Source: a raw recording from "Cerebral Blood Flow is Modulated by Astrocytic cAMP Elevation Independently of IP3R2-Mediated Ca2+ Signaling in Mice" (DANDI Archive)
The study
The authors ask whether a rise in cAMP in astrocytes, which wrap the brain's blood vessels, changes vessel diameter, and whether that needs calcium release through the IP3 receptor type 2. In test mice, cortical astrocytes carry bPAC, a bacterial enzyme that makes cAMP under blue light.

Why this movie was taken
It is one of many recordings, from the control group compared with the bPAC mice. Female C57BL/6j mouse, 11 weeks, ketamine-xylazine anaesthesia; somatosensory cortex seen from above with a one-photon macroscope. A red calcium indicator in astrocytes brightens as calcium rises; vessels are dark and single cells are not resolved. Left: fluorescence, fixed contrast. Right: smoothed change from the first 14 s (mid-grey none, white brighter, black dimmer; -20% to +20%). A 25 ms blue-light pulse is expected at about 14 s, but its time is not stored or clearly visible in this file. Imaged at 5 Hz, three raw frames averaged (about 0.6 s per frame); 0 to 89.4 s, an excerpt of a longer recording. Blood volume, movement and bleaching also change brightness; motion and bleaching are not corrected. Scale not recorded.

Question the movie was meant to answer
Does the astrocyte calcium signal or the look of the vessels change around the blue-light pulse in a control mouse, and if so when and where?

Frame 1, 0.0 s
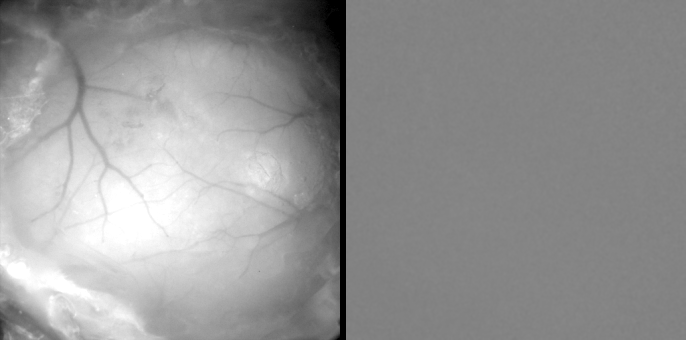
Astrocytes fill the somatosensory cortex beneath this network of surface vessels. Their endfeet wrap the vessels that dive into the tissue, so they can both sense and influence vascular tone. Their calcium indicator makes the cortex glow as a pooled signal from many cells, while the vessels stand out dark because blood carries no indicator and haemoglobin absorbs light. A thick dark trunk splits into finer branches, and similar dark trees enter from the opposite side. A few much paler, straighter vessels enter beyond the trunk's outer branches and cross them. The dark trees are probably veins and the pale ones arteries, since deoxygenated blood and wide vessels usually look darker, but contrast alone does not prove this.

In other work, astrocyte calcium rises largely when Gq-coupled receptors, for example those for noradrenaline, produce IP3 and open IP3R2 stores. cAMP is a separate messenger that may interact with that pathway. In bPAC mice, blue light would raise cAMP directly. As a control, this mouse should lack that light-driven step, so it tests whether light itself, or spontaneous activity, alters calcium or vessels.

The cortex is now at rest: the change map is almost uniformly neutral, so pooled astrocyte calcium sits close to its average for the first 14 s, with no local surge or wave. Ketamine-xylazine probably helps keep it quiet, since anaesthesia suppresses astrocyte calcium events in other studies (PMC4318346). The uneven resting brightness probably reflects illumination, expression and tissue clarity, and does not by itself indicate calcium differences.

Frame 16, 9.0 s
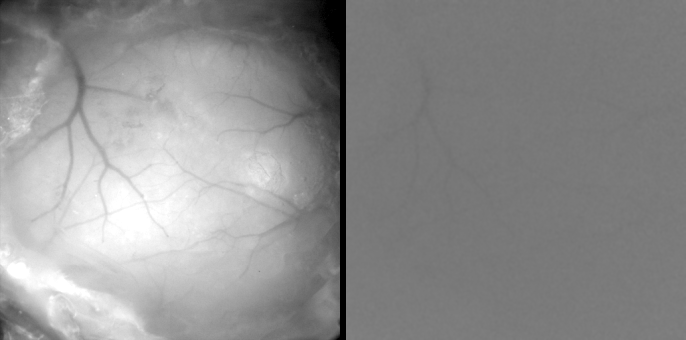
The cortical blood supply probably begins to shift here, before the expected blue pulse and without any sign of an astrocyte calcium rise. After only a very slight, even drift down to 7.2 s, the whole cortex dims a little by 9.0 s. The large trunk and its branches dim most, with a fainter trace along the vessels entering from the opposite side.

Astrocyte calcium release would brighten the indicator, so this dimming along the vessel tree fits more light being absorbed by haemoglobin, from a small rise in blood volume or a change in oxygenation. Dilation is possible, but no vessel is visibly wider in the fluorescence view. A small fall in calcium or in illumination could contribute to the general dimming. A sideways shift would leave paired bright and dark edges, which are absent.

If the pulse does come near 14 s, this change is spontaneous, so the resting state is less steady than it first looked.

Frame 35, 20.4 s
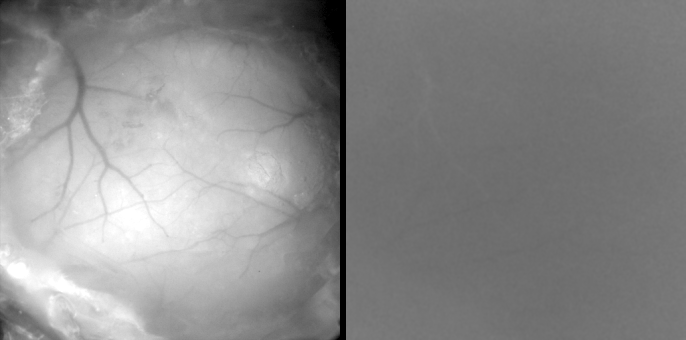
The cortex is losing signal along a decline that began before the expected pulse, and its astrocytes show no calcium surge. The tissue dimming of 9.0 s has not recovered: the map average lies about 1 percent below baseline at 9.0 s and still at 14.4 s, lifts only briefly to about 0.6 percent below at 16.8 s, then reaches 2 percent below by 20.4 s, nearer 3 percent in the centre. This last step is no steeper than the fall between about 5 and 9 s, so nothing marks it as a light response. A slow fall in calcium, bleaching or more blood could each contribute.

The vessels behave separately from that slope. The dark trunk reverses quickly: lighter than the tissue at 12.6 s, slightly darker at 14.4 s and lighter again at 20.4 s. The thin lines that darken at 20.4 s are not the dark opposite trees but the pale, straight vessels that cross the trunk's branches. They also darkened at about 9 s and 13.5 s, less strongly. If they are arteries, mild dilation would let more haemoglobin absorb light there, but falling calcium in the endfeet around them could look similar, and no widening is visible.

Blue light alone can dilate arterioles in other work (PMC5290324), but the earlier darkenings before 14 s make a spontaneous vessel rhythm the simpler reading.

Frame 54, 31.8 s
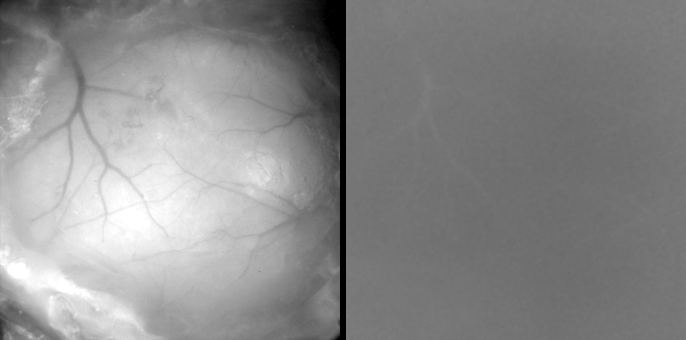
The cortex pauses in its decline, and astrocyte calcium still shows no surge or spreading wave. The map average stays about 2 percent below baseline, dipping slightly at 22.8 s and easing by 31.8 s, with the loss greatest over the central cortex and the side opposite the large trunk. Such a pause argues against one smooth process such as bleaching acting alone; blood content probably moves up and down on top of it.

The vessels show where that variation may come from. The pale crossing vessels stay dark to about 22.8 s and recover by 24 s. The large trunk and its branches darken afterwards, at about 23 s, lighten at 25.8 s, darken at 28.2 s and lighten again from 29.4 s. The dark opposite trees follow the same course as the trunk. If the pale vessels are arteries and the dark ones veins, this order would fit a change in arterial tone reaching the veins a second or two later. Reversals every few seconds lie within the vasomotion range reported in awake mice, 0.05 to 0.25 Hz (PMC12361817), though slow breathing-related changes remain possible. No vessel visibly widens or narrows, and nothing here is tied to the pulse.

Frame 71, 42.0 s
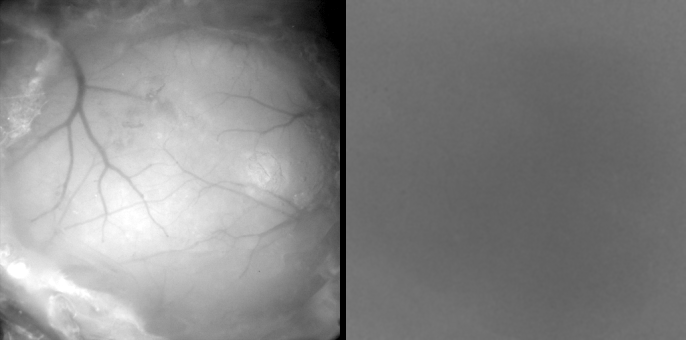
The cortex resumes dimming, and its astrocytes still show no calcium surge or wave. The loss deepens to roughly 4 to 5 percent over the central cortex by 42.0 s, with less on the side opposite the large trunk and least at the upper and lower-left margins. A slow rise in blood volume, a falling calcium baseline or bleaching could each produce this. The loss spreads beyond any one vessel, which suits bleaching, but after the pause at 24 to 32 s it comes in steps, so bleaching is probably not the only influence.

The large trunk keeps fluctuating against the tissue: lighter from 33.6 to 34.8 s, nearly level by 37.2 s, lightest at about 40 s and level again at 42.0 s. The dark opposite trees rise and fall with it, which favours a shared cause acting through the blood. Their outlines do not shift, and the trunk's measured width does not change with the flicker, so movement explains it poorly; blood content or oxygenation changing inside the vessels fits better. Nothing here looks like a response timed to the pulse.

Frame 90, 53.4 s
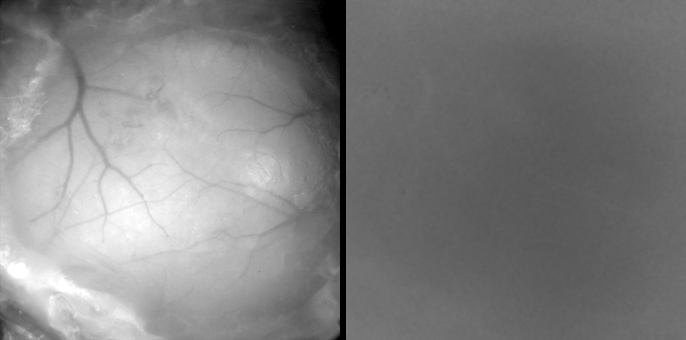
The cortex keeps dimming, and its astrocytes still show no calcium surge or wave. The loss over the central cortex reaches about 5 percent at 43.2 s, eases for several seconds, then deepens to nearly 6 percent by 52.2 s, with the margins less affected. A decline without a front or local onset fits bleaching or a slowly falling calcium baseline, with small swings in blood content laid over it.

The large trunk and its branches stand out as lighter than the tissue at 43.8 s, blend in at 45.6 s, and lighten again at 49.8 to 51.6 s before fading. At these peaks the trunk is dimming less than its surroundings, not rising above baseline. The dark opposite trees take part in the same swing. The pale crossing vessels are lighter than the tissue at about 50 s and lose that lightness near 52 s, when the tissue is also at its dimmest, as expected if more blood fills both.

The light trunk does not count against arterial dilation, because the trunk is probably a vein, and veins change diameter little. Less blood or a change in oxygenation inside it could explain the light trace; it does not visibly narrow.

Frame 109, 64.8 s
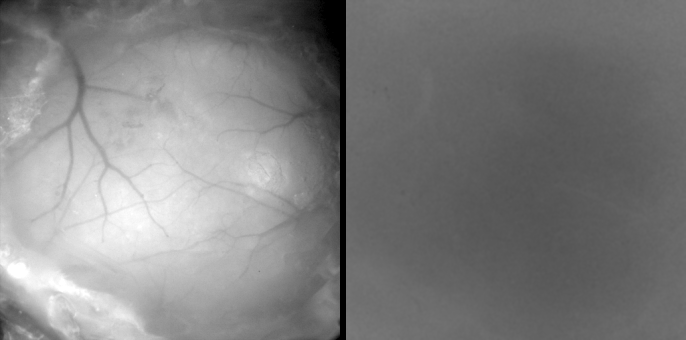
The astrocytes still show no calcium surge or wave about 50 s after the expected pulse, and the cortex's slow dimming has nearly levelled off in this stretch. The loss stays near 5 to 6 percent over the central and opposite-side territory, with the margins less affected. This pause fits bleaching slowing down, a calcium baseline settling at a lower level, or a little less blood in the tissue for a few seconds; the pooled signal cannot separate them.

The pale crossing vessels now show their clearest lightening so far, from about 55.8 s to a peak at 57.0 s, and the large trunk and dark opposite trees follow at 58.8 s. If the pale vessels are arteries, mild constriction would do this by letting less blood absorb light, with the veins changing after them; a brief calcium rise in their endfeet could brighten the same lines and cannot be excluded. The dark trees nearly blend in again at 61.2 s, lighten at 63.0 s and leave a faint trace at 64.8 s.

This order, pale vessels first and dark trees about 2 s later, is hard to explain by movement of the whole brain. Similar vessel swings preceded the pulse time, so they are no evidence of a light response.

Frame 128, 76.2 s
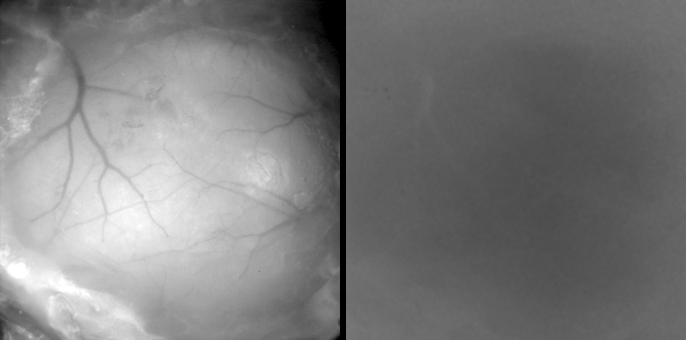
The astrocytes remain without a calcium surge or wave about a minute after the expected pulse, while the cortex dims slightly further, to about 7 percent over the central territory and somewhat less toward the opposite side. This slow creep still fits bleaching or a gently falling calcium baseline.

The large trunk stands out lighter than the tissue at 67.8 s, fades at 70.8 s, is strongest at 73.2 to 73.8 s and nearly blends in at 75.0 s. The dark opposite trees peak with it, but one long oblique vessel on that side stays light through 74.4 s, so the decline is less uniform than the rise. Two trees that peak together without visible widening or narrowing probably share a change in blood content or oxygenation. The interval of about 5 to 6 s between peaks falls within the vasomotion range known from other work.

The trunk now keeps a faint light trace even between peaks. Mild constriction or lower blood content could do this, but no narrowing is visible; bleaching may simply reduce the indicator-rich tissue proportionally more than the vessel.

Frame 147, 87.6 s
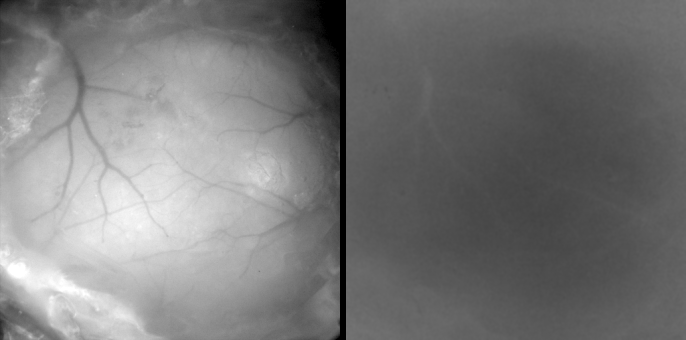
The astrocytes show no calcium surge or wave to the end of this interval, about 73 s after the expected pulse, while the cortex creeps to roughly 8 percent below baseline in the centre and about 6 percent averaged over the field. Bleaching or a slowly falling calcium baseline still fits best.

The large trunk and its branches lighten along their whole length at 78.0 to 79.8 s, sink back at 81.6 s, return at 82.8 s, and lighten most strongly at 85.8 s before fading by 87.6 s. The dark opposite trees join nearly as strongly. The pale crossing vessels are lightest at 84.0 s, just before the trunk's peak, so the pale vessels again lead the dark ones by about 2 s. If they are arteries, this sequence would fit a slow rhythm in arterial tone passing into the veins.

Trunk peaks now come about 3 to 5 s apart, inside the 0.05 to 0.25 Hz vasomotion range of other work (PMC12361817). Heartbeat undersampled at this frame rate could mimic a slow rhythm, and breathing could drive blood content, but a steady lead of one vessel set over another is better explained by blood moving through the network. No trunk narrowing is visible.

Similar vessel swings occurred before 14 s, so this control recording shows no clear light-timed calcium or vessel response, though small diameter changes could escape this view.

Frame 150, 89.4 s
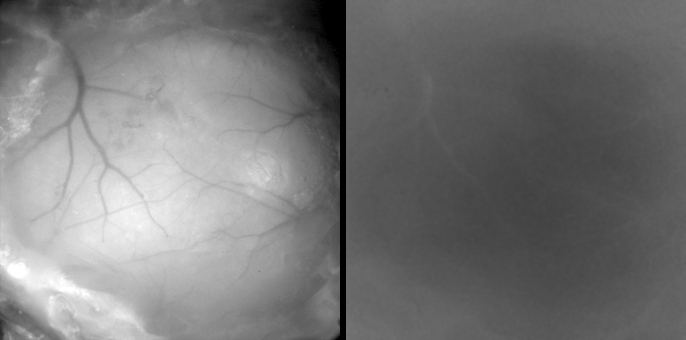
The astrocytes end this excerpt as quietly as they began it. No calcium surge or wave appears by 89.4 s, about 75 s after the expected pulse, and the slow cortical dimming is essentially unchanged, at 8 to 9 percent in the centre and about 6 percent averaged over the field.

The vessels hardly change over these last two seconds. The large trunk and the dark opposite trees keep a moderate light trace from 88.2 to 89.4 s. One trunk branch looks a little clearer than its neighbour at 89.4 s, but the difference is very small and lasts a single frame, too little to say that vessel muscle, breathing or movement acted on one branch alone.

In this control mouse, then, the pooled astrocyte signal and visible vessel width show no clear response to light, while the vessels' blood content or oxygenation probably fluctuates spontaneously. The gradual loss is probably largely bleaching, though a falling calcium baseline or slowly changing blood content remains possible. One recording cannot exclude small diameter changes or single-cell calcium events.

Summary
Astrocytes wrap cortical vessels with endfeet and can influence vascular tone. Their indicator brightens as calcium rises, while haemoglobin absorbs light, so this pooled signal mixes astrocyte calcium with blood. The astrocytes showed no calcium surge or wave. The cortex dimmed throughout, in steps: about 1 percent below baseline by 9.0 s and still so at 14.4 s, 2 percent by 20.4 s, a pause to about 32 s, then a slower decline to roughly 6 percent over the field and 8 to 9 percent in the centre by 89.4 s. Bleaching probably explains much of this, though falling calcium or changing blood content could contribute. Two sets of vessels fluctuated on top. The dark trunk and the dark opposite trees lightened and darkened together every 3 to 9 s. A paler, straighter set crossing the trunk's branches swung about 1 to 2 s earlier, and the tissue dimmed as the pale vessels darkened. The dark trees are probably veins and the pale ones arteries, so a spontaneous vessel rhythm is the likeliest cause. The trunk's depth changed, but its measured width varied by less than about 1 percent with these swings.

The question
For this mouse, the movie shows no clear response to the light. No part of the cortex rose above its starting level after 14 s. The same kind of view does reveal calcium responses: a bPAC mouse given the same pulse brightened by roughly 10 percent within about 9 s, and this control mouse, awake, showed spontaneous rises of similar size. The tissue's average decline was equally steep in the 14 s before the expected pulse and the 11 s after it, about 0.15 percent per second, so the pulse did not start it. The pale vessels darkened most at 20.4 to 22.2 s, but they also darkened at 9.0 and 13.5 s, and swung just as far the other way at 57 s. A small light effect on top of that rhythm cannot be excluded. Without a stored pulse time, bleaching correction or single-cell resolution, one recording cannot settle small responses.

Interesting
1. The pale vessels led the dark ones by 1.2 to 1.8 s, in both halves of the recording. This fits arterial tone changing first and venous blood content or oxygenation following. Confidence is moderate for the order and low to moderate for the vessel classes; endfoot calcium could also change brightness along the pale vessels, and in a repeating rhythm a lead is hard to tell from a lag. Two-wavelength reflectance imaging with arteries and veins identified would test it.

2. The field lost about 7 percent here against 2 to 3 percent in three other anaesthetised controls, including another recording of this mouse. Stronger excitation light with faster bleaching, a falling calcium baseline or changing blood content could explain the difference. Confidence is low. A calcium-insensitive red fluorophore, haemoglobin correction and matched light power would separate these.

3. The vessel swings have most of their power between 0.05 and 0.25 Hz, the vasomotion range in awake mice (PMC12361817). Measured image shift was negligible, which makes movement a poor explanation. Confidence is moderate, because an undersampled heartbeat or breathing-related blood changes could still add to them. Faster imaging with heart and breathing records would decide.

